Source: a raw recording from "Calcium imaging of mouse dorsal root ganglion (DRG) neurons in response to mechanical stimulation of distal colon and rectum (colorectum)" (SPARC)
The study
The authors keep dorsal root ganglia (DRGs) connected to the mouse colorectum ex vivo, apply mechanical and chemical stimuli to the gut, and image which sensory neurons respond and where they lie in thoracolumbar and lumbosacral ganglia.

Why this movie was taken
It is one of many routine recordings, not selected for what it shows, and may be uneventful. It films the T13 DRG of a female mouse (29.7 weeks, saline group). VGLUT2 sensory neurons express GCaMP6f, brighter when calcium rises; only a small share of a ganglion's neurons serve the colon. The stimulus, read from the file name, is probably graded distension (15 to 60 mmHg); onset times are not recorded. Widefield, 175 frames, about 35 s (timed from this mouse's other recordings), one frame kept in 12, so brief events can be missed. Scale unknown. Top: fluorescence as deposited, reduced in size. Bottom: same field, aligned and lightly smoothed, showing rise over baseline relative to surroundings (black none, white 5%). It hides field-wide changes; focus shifts, movement or drifting debris can light it up, and rings or crescents are probably dust on the optics.

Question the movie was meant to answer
Do any neurons in this ganglion change their calcium signal during the recording, and if so, where and when?

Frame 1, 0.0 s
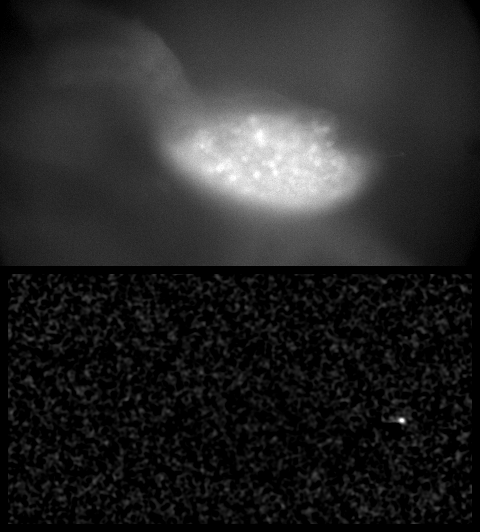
The T13 ganglion holds the cell bodies of sensory neurons whose single axon splits, one branch running out to the periphery and the other into the spinal cord. Here a broad, dim trunk, either root or spinal nerve, joins one end of the ganglion. Some T13 neurons are known to reach the colon through the splanchnic nerves. When distension stretches their endings in the gut wall, mechanically gated channels depolarise them, and spikes travelling back to the soma open voltage-gated calcium channels there. GCaMP6f then brightens over a fraction of a second and fades more slowly, so a responding neuron should appear as a soma-sized flash, perhaps repeating or growing with pressure.

At this moment the ganglion looks quiet. Many somata stand out by resting GCaMP6f fluorescence, which probably reflects differences in expression, depth and resting calcium rather than firing, and none rises above its baseline. The only strong signal lies outside the ganglion, beyond the end opposite the trunk, at the tip of a thin strand. Because no cell body is evident there, it is more likely a loose fibre or connective tissue shifting in the bath than a neuron responding, though one frame cannot exclude calcium in a stray axon.

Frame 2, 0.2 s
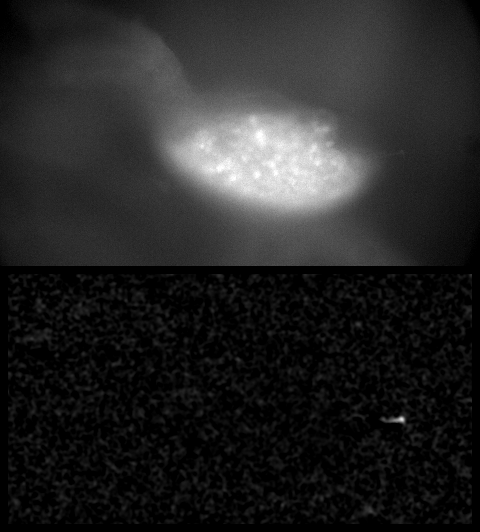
The ganglion's neurons stay at rest: no soma rises above baseline, so nothing yet indicates that spikes from the gut are loading a T13 cell body with calcium. A fifth of a second is long enough for GCaMP6f to begin reporting a burst, but too short to say whether any stimulus has started.

The strand beyond the ganglion's free end has changed. Its signal, concentrated at the tip before, now runs back along much of its length, while the tip is somewhat dimmer. The strand also seems to have tilted slightly, and the signal is bordered on one side by a dark band, as expected if it has swung off its average position. This strengthens the reading that a loose fibre or connective-tissue strand is swaying in the bath. A calcium rise spreading along an axon would brighten it in place, so that now looks less likely, though it is not excluded.

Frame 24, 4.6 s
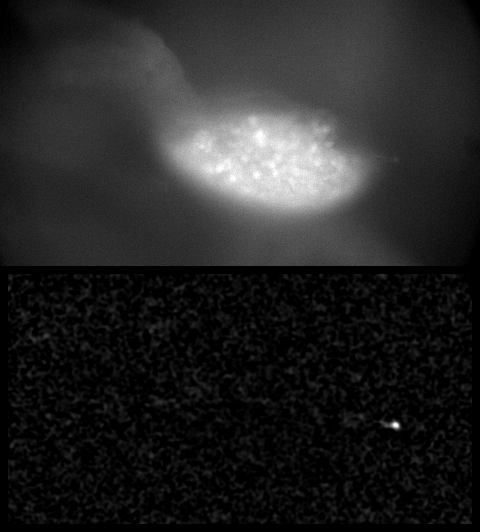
The T13 neurons stay quiet through the first 4.6 s: no soma rises and holds above its baseline. A colonic afferent firing steadily under sustained distension would probably keep its soma bright across several frames, so a strong, maintained response is unlikely in the cells in focus. Isolated spikes could still be missed. The silence may mean that pressure has not yet been applied, that it is below threshold, or that few of these visible neurons supply the colon.

The strand beyond the free end now looks clearly mechanical. Its tip is displaced in the raw fluorescence as well: it swings sideways and slightly toward the ganglion, partly returns at about 3.2 s, then swings out again, while its signal fades and recovers. An axon filling with calcium would brighten without moving, so a loose fibre swaying in the bath explains this better, probably driven by fluid flow. That motion says nothing about whether the gut has been stretched.

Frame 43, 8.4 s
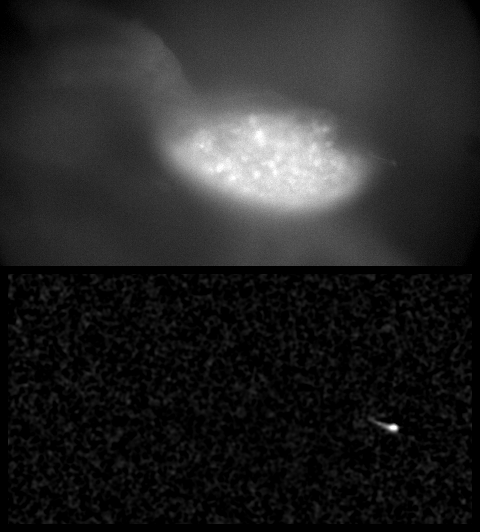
The T13 neurons remain silent to 8.4 s: no soma lights up and stays above baseline, and the pattern of brighter and dimmer cell bodies keeps its resting look. A focus shift or movement of the whole ganglion would have changed many soma edges together, so the cells appear to be held steadily enough for a clear response to show. If pressure has already risen, it has not driven strong, lasting firing in the visible neurons; brief bursts remain possible.

The strand keeps moving independently of the ganglion. Its tip holds roughly in place until 5.8 s, nearly disappears and looks doubled at 6.4 s, returns, blurs at 7.8 s, then lies tilted and drawn slightly toward the ganglion at 8.4 s. The fading probably reflects motion or a change of depth, not calcium clearance, since the tip is displaced as it recovers. The irregular timing suits a fibre tethered at the ganglion and pushed by bath flow.

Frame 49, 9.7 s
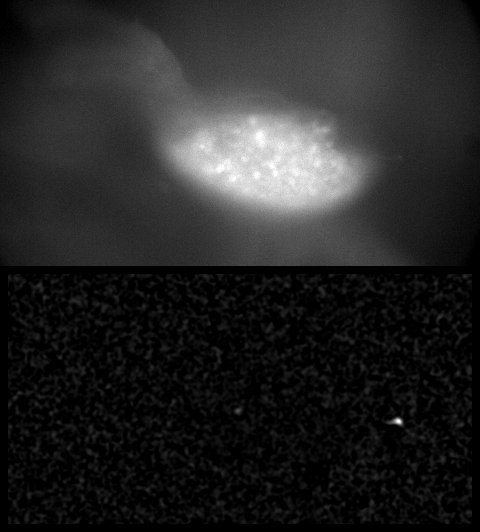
One neuron in the ganglion's interior is probably taking up calcium, the first likely response in this movie. A weak, soma-sized rise emerges at about 8.6 s, is clearer by 9.3 s and still climbs at the same place through 9.7 s, in the half nearer the trunk, about two cell widths from the brightest resting cell body. The cell itself is dim at rest. Its persistence over several frames sets it apart from the surrounding flicker, and its neighbours do not change with it, so a shift of the whole ganglion is unlikely. Spikes reaching this soma and opening its calcium channels would fit, and a climb of more than a second suggests several of them. The soma brightens by only one to two percent against its surroundings, probably because firing is sparse or the cell lies deep under scattered light. Whether gut stretch drove it or it fired spontaneously cannot be told without the stimulus onset.

The other visible neurons stay quiet. The strand still sways, its tip fading, doubling and ending farther from the ganglion, unrelated to this cell.

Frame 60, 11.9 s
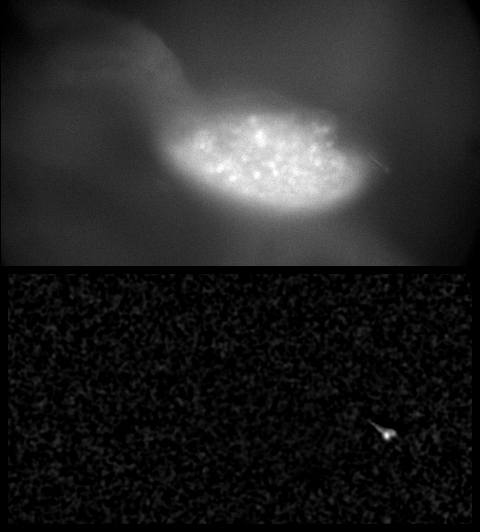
The neuron in the ganglion's interior has returned to baseline: its weak rise peaks at about 9.9 s, drops to roughly half by 10.3 s, lingers there until about 10.9 s and cannot be told from the background after about 11.2 s. The whole event therefore lasted some two and a half seconds. In intact mouse DRG, GCaMP6f resolves single spikes at up to 4 per second [PMC6513768], so an event this long probably reflects a short train of spikes, after which pumps and exchangers clear the calcium. Sustained firing to a long-held pressure would have kept the soma bright, so this looks more like spontaneous activity or a brief response, though neither can be assigned without the stimulus time. The ganglion shifted by less than a tenth of a cell width at about 9.7 to 10.9 s, too late and too little to have produced the rise.

No other soma rises. The strand sways modestly until 11.5 s, then by 11.9 s swings sharply to one side and lies at a steep angle. The ganglion's cell bodies show no comparable displacement, so the jolt was probably local bath flow, not tissue movement.

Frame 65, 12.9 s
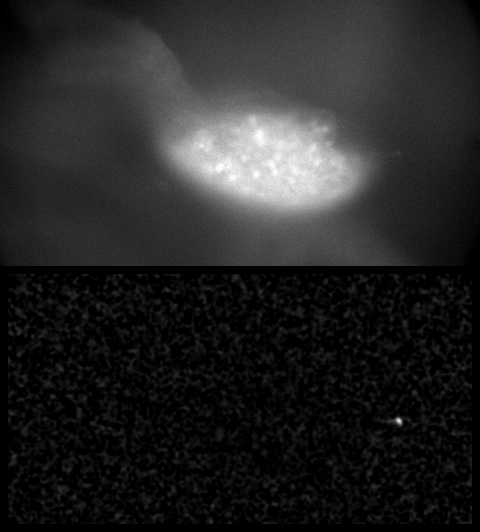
The T13 neurons stay at rest through 12.9 s: no soma rises above the flicker, and the interior neuron has not clearly brightened again in the nearly two seconds since it faded. A neuron driven steadily by a maintained stretch would probably have reloaded its soma with calcium by now, so its one small event still looks like a single short spike train. Sparse spikes in deep or dim cells could still go unseen.

The strand holds its steep tilt until 12.5 s, then swings back between 12.5 and 12.7 s to lie nearly level, its tip ending farther from the ganglion. The signal briefly marks both the old and new positions, probably because the smoothing blends neighbouring frames, which may also explain the earlier doubled tips. Such an abrupt change of place, with no soma responding, again fits a tethered fibre pushed by bath flow.

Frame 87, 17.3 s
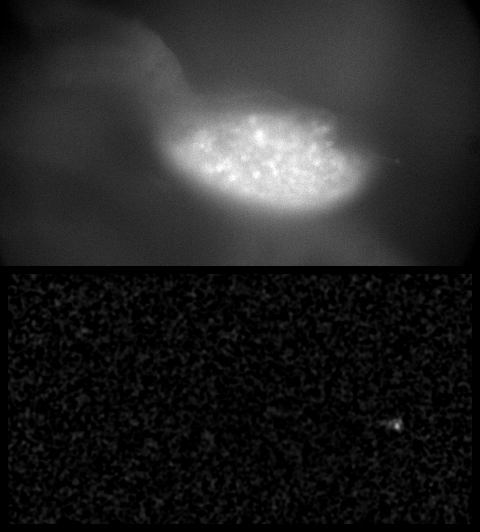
The T13 neurons remain silent through 17.3 s, about halfway through the recording: no soma rises clearly above the flicker, and the interior neuron shows no convincing second event in the roughly six seconds since it faded. Repeated firing under a held or rising pressure would probably have brightened it again, so one short spontaneous spike train fits better so far than a maintained distension response. A brief onset response that adapted quickly is still possible, as the stimulus time is unknown.

The strand stays in motion. It lies nearly level until 13.7 s, is steeply tilted with a sharp, bright tip at 14.3 s, has swung back by 15.1 s, then tilts again before its tip smears and dims from 16.5 s. The signal is strongest when the tip pauses in one place and weakest when it moves between positions, so its brightness probably tracks motion, not calcium.

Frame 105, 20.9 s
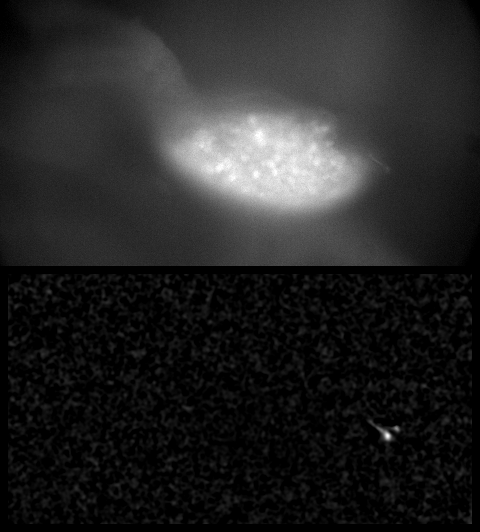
The T13 neurons stay at rest through 20.9 s: no soma rises and holds above the flicker, and the interior neuron has shown no convincing second event in nearly ten seconds. If the colon is being stretched by now, the visible cells are not answering with strong, sustained firing. Without the stimulus time, silence before stimulation looks the same, and single spikes in deep or dim somata could be missed.

The strand alone changes. It lies nearly level at 17.9 and 18.5 s, smears at 19.1 s, is steeply tilted by 19.7 s, blurs again and is tilted once more at 20.9 s. The raw fluorescence then shows one tilted strand, so the second spot near its former tip is probably a blend of neighbouring frames, not a branch. The signal is also very bright when the strand rests level at 17.9 s, which again ties it to the tip pausing in one place, still motion rather than calcium.

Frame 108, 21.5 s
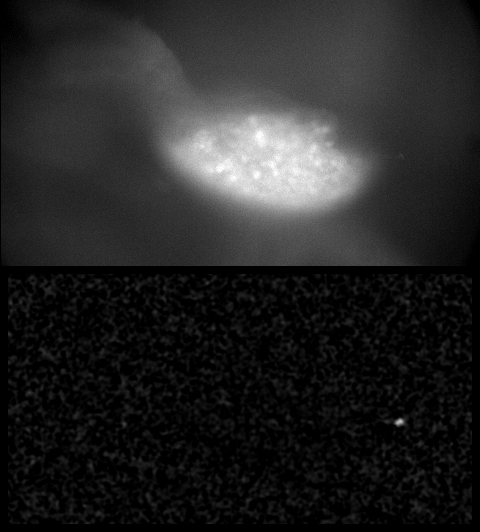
The T13 neurons stay at rest from 20.9 to 21.5 s: no soma rises above the flicker, and the interior neuron remains at baseline. This interval is long enough for GCaMP6f to reveal the start of a strong burst, so no vigorous volley appears to have reached the cells in focus. Weak firing could still be missed.

The strand makes another swing, from steeply tilted to nearly level, its tip ending farther from the ganglion. Most of the displacement occurs by 21.1 s, with a slower drift afterwards, as expected of a flexible, tethered fibre relaxing in moving fluid. Its signal shrinks to the tip by 21.5 s, probably because the shaft now lies near its average position while the tip still lies off it. The second spot at 20.9 s matches where the tip sits in the frames just before and just after, so the smoothing probably blended it in from both sides.

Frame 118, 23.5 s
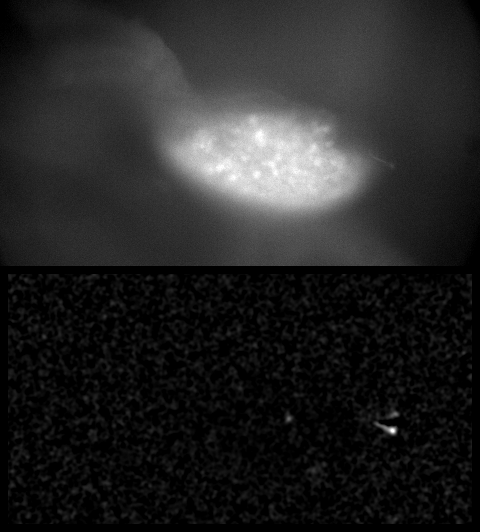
A second neuron may now be responding, this time in the half of the ganglion nearer the free end, so it is probably a different cell from the earlier candidate. A faint, soma-sized rise emerges at about 22.9 s, is still visible at 23.1 s and is stronger by 23.5 s, all at one place. Calcium entering with a short burst of spikes and summing in GCaMP6f would build up this way. Its immediate neighbours do not change with it, which argues against tissue movement, but the rise is still small. A fainter, diffuse brightening near the ganglion's margin could be a deep, blurred cell or a slight edge shift, and I would not yet count it. With no stimulus time, gut stretch and spontaneous firing remain equally open.

The strand smears, then swings from level to steeply tilted by 22.9 s. Its extra streak is probably frame blending, since the raw fluorescence shows one strand.

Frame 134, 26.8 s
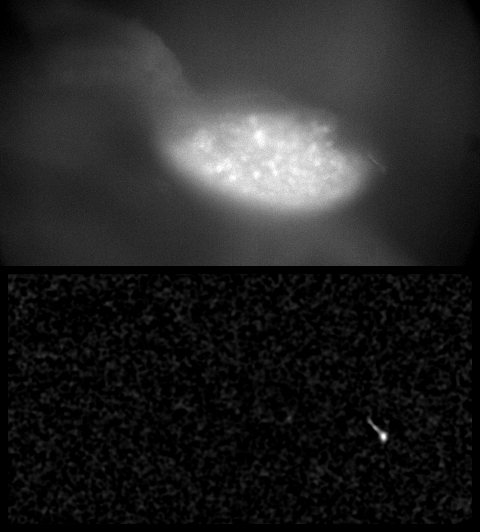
The second neuron, in the half nearer the free end, now gives the movie's most convincing calcium transient. Its soma keeps climbing at one fixed spot from 23.5 s to a peak near 24.8 s, about four percent above its earlier level relative to its surroundings, falls to a little over half by 26.1 s and still holds some two-fifths of the peak at 26.8 s. With its onset near 22.8 s, the event has lasted four seconds and is not over, already longer and stronger than the first neuron's two and a half seconds. A single spike would probably have faded sooner, so I suspect a train lasting about two seconds kept calcium channels opening; when it slowed or stopped, clearance outpaced entry. This could be an afferent adapting to gut stretch or a spontaneous burst; without the stimulus time neither can be chosen.

No other soma follows it. The diffuse brightening near the margin holds faintly in one place but has not grown into a clear cell response. The strand keeps swinging, ending steeply tilted, while the responding soma stays in place, so tissue movement is an unlikely cause.

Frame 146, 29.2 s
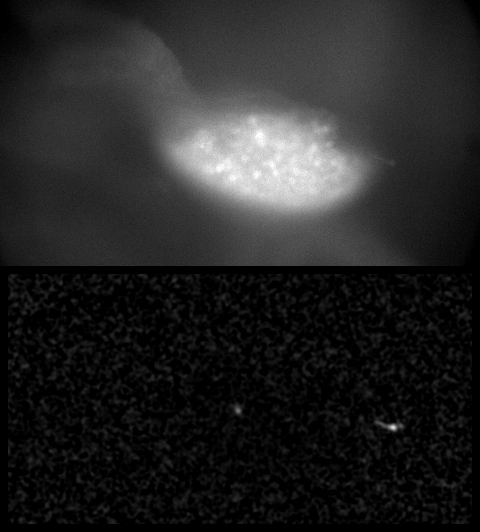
A neuron in the ganglion's interior is loading with calcium, in the half nearer the trunk and near the brightest resting cell body. It lies at the same spot as the first neuron to respond, so it is probably that cell firing again after some 16 seconds of silence. Its soma emerges faintly between 27.2 and 27.6 s, looks diffuse at 28.0 s, and is compact and brightest at 29.2 s. A rise over nearly two seconds suggests repeated spikes adding calcium faster than pumps and exchangers remove it. A recurrence makes chance flicker an unlikely explanation for the first event.

The second neuron, nearer the free end, stays faintly bright until about 27.6 s and by 28.0 s drops to a weak plateau of about a quarter of its peak, still present at 29.2 s. Its main transient lasted about five seconds, and sparse firing or slow clearance may be keeping some calcium in the soma, so the two cells now overlap in time. Different distension thresholds or independent spontaneous firing could produce this succession. The strand meanwhile flips repeatedly between tilted and level, but the interior soma keeps brightening in place, so motion is an unlikely cause.

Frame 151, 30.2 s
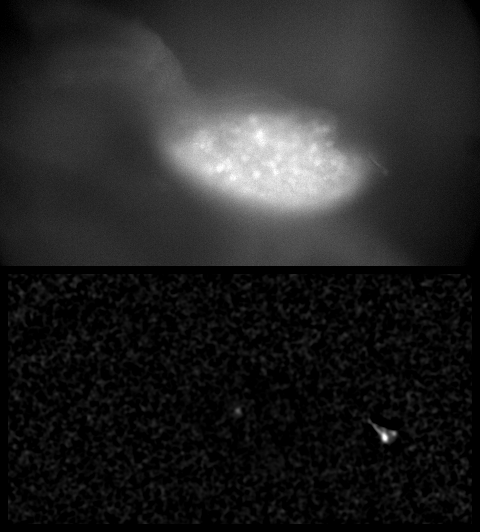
The interior neuron near the brightest resting cell body keeps its calcium raised after a small dip: its signal, strongest at 29.2 s, falls by about a fifth by 29.8 s, then levels off at the same spot through 30.2 s. Clearance by pumps and exchangers would have carried it steadily down had firing stopped, so further spikes are probably still topping it up, at a somewhat lower rate. The event has been visible for over two and a half seconds and is still near its peak, already as long as this cell's whole first event, so a longer spike train is likely this time. GCaMP6f at this sampling cannot separate the individual spikes.

The second neuron, nearer the free end, holds its weak plateau at about a quarter of its peak, and no other soma joins in, so there is no sign of a broad population response to a shared stimulus. The strand dims by 29.6 s, then swings from nearly level to steeply tilted, mostly between 29.8 and 30.0 s, while the interior soma holds steady in place. That independence again argues that the soma signal is calcium rather than movement.

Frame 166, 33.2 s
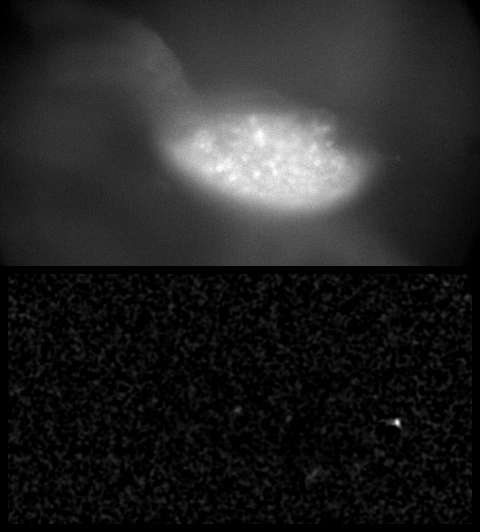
The interior neuron near the brightest resting cell body is still holding extra calcium. Its soma brightens slightly again at 30.6 s, nearly regains its peak by 31.2 s, then weakens from 31.8 s and retains about half its peak at 33.2 s. With onset near 27.4 s, this event has lasted almost six seconds, as further spikes likely kept topping up calcium before clearance won. Such a train could be a slowly adapting reply to gut stretch or spontaneous firing.

A faint spot in the half nearer the free end, seen at 32.2 s and 33.2 s, lies exactly on the second neuron, so it is that cell's lingering low plateau rather than a new soma responding. A diffuse glow at the ganglion's lower margin strengthens from about 31.8 s, where a weaker glow accompanied the second neuron's transient at about 23 to 27 s. It spans about two cell widths while the margin on either side stays unchanged, which suits a deep, blurred neuron better than a shift of the edge, though it is too blurred to settle. The strand keeps swinging and ends nearly level, while the interior soma stays in place.

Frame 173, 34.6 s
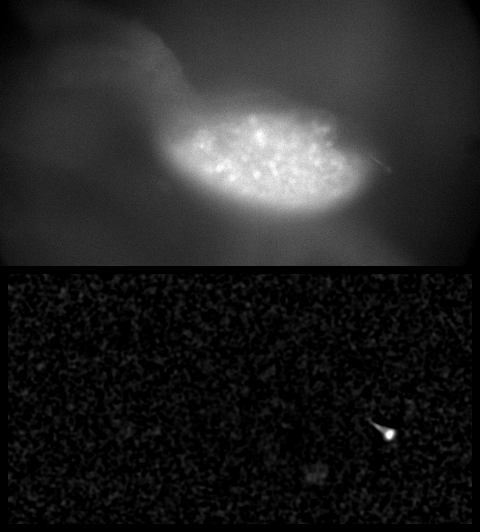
The interior neuron near the brightest resting cell body is finishing its transient: its soma drops from about half its peak at 33.2 s to roughly a third by 33.6 s and sinks into the flicker by about 34.4 s. Calcium has probably returned close to rest after nearly seven seconds, the longest clear soma event here. The second neuron's faint plateau, nearer the free end, also falls away between 33.2 and 34 s. The two cells therefore go quiet at about the same time, as the end of a shared stimulus might cause, although two cells could coincide by chance.

The glow at the lower margin persists in one place to 34.6 s. It forms a patch rather than a line along the edge, which keeps a deep, blurred neuron more likely than an edge shift, though neither is settled. It does not follow the strand, which swings to a tilt, back and out again within a second.

As the recording ends, two neurons remain the likely responders: the interior cell, probably twice, and the one nearer the free end, once with a long, weak tail. This sparse, staggered activity could fit a few colonic afferents or spontaneous firing; without the stimulus time, the movie cannot separate them.

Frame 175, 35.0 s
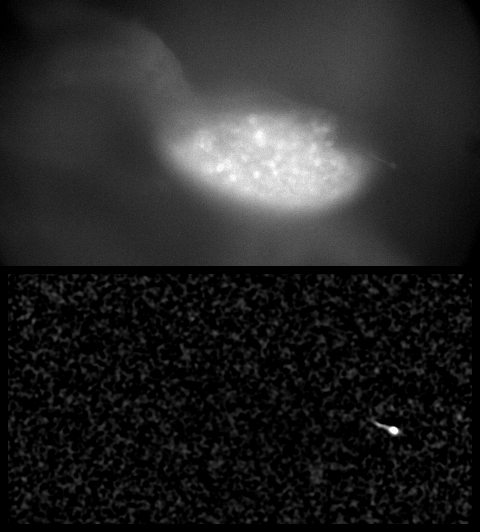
The patch at the ganglion's lower margin is the only possible cell signal left. It looks fainter and more broken up at 35.0 s than at 34.8 s, but the last frame is grainier, probably because the smoothing has no later frame to draw on, and the raw fluorescence there has not fallen. The patch therefore still holds as recording stops, just over three seconds after it strengthened near 31.8 s. That would suit a spike train in a deep neuron whose light is scattered by the tissue above. Because it sits on the blurred edge of the ganglion, where a slight change of focus also alters brightness, I would keep it as a third, unconfirmed candidate.

The two likely responders, the interior neuron and the one nearer the free end, stay near baseline, and no other soma clearly joins them. The strand swings from a steep to a shallower tilt, its tip ending farther from the ganglion, while the cell bodies hold their places. The movie therefore ends with sparse, staggered activity and no broad shared response, leaving gut stretch and spontaneous firing both open.

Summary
T13 sensory neurons carry signals from the periphery, including the colon, to the spinal cord. Spikes reaching a soma open calcium channels, and GCaMP6f brightens until pumps and exchangers clear the calcium. The ganglion stayed almost silent for its first 22 s. The exception was a weak rise of about two and a half seconds in an interior neuron near the brightest resting soma (about 8.5–11 s). A second neuron, nearer the free end, then brightened strongly from about 22.8 to 27.6 s, peaking near 24.8 s, and kept about a quarter of that rise until about 33.5 s. As its main transient ended, the interior site brightened again for nearly seven seconds (about 27.4–34 s), probably through repeated spikes. A diffuse patch at the lower margin glowed weakly at about 23–27 s and more strongly from 31.8 s to the end; it may be a deep neuron. The thin strand beyond the free end gave the most persistent strong signal, but its tip moved with it, so it was probably a tethered fibre swaying in the bath. The visible somata held their places to within about a tenth of a cell width.

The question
Yes, probably two neurons, though the cause is open. The interior cell, in the half nearer the trunk, rose by one to two percent relative to its surroundings at 8.5–11 s and by two to three percent at 27.4–34 s. The frames at 9.7 and 29.2 s show the rise at the same spot, and it is absent at 20.9 s and close to baseline at 35.0 s. The cell nearer the free end rose by about four percent at 22.8–27.6 s, clearest from 24 to 25.5 s, with a weak tail to about 33.5 s. The lower-margin patch is unconfirmed. With one frame kept in 12, brief or deep events could be missed. The movie cannot show whether gut distension caused the rises, because stimulus times are unknown.

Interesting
1. The interior neuron probably fired twice, its onsets about 19 s apart, with a much longer second event. This could mean ongoing discharge, or recruitment by rising pressure. I am confident of the shared site, but not of the cause. The second neuron's site also brightened, from about 29 s, in another recording of this ganglion at a different focus, so that cell is active more than once. Repeated recordings with logged pressure, and without distension, would test whether the activity is evoked.

2. The second neuron's transient and the interior cell's second event began nearly five seconds apart, and both cells went quiet within about a second of each other near 33–34 s. Published work with this type of preparation used 15, 30, 45 and 60 mmHg steps of five seconds each [PMC6513768], so the spacing could reflect successive steps. Against that, low- and high-threshold afferents in that study answered every step above threshold, and one soma in an L6 recording from this dataset brightens in four bouts five to seven seconds apart, a pattern neither cell here shows. Chance, or signalling between neighbouring neurons and satellite glia, could also explain the timing. Confidence is low. Repeated pressure ramps would show whether the order recurs; a gap-junction or purinergic blocker would test coupling.

3. The strand has a compact, fluorescent tip. It could be a cut axon with a swollen end that retains GCaMP6f, or autofluorescent connective tissue. I am confident it moves, but unsure what it is. Stopping bath flow would test the motion; neurofilament staining and stimulation of the nerve would test whether it is an axon.

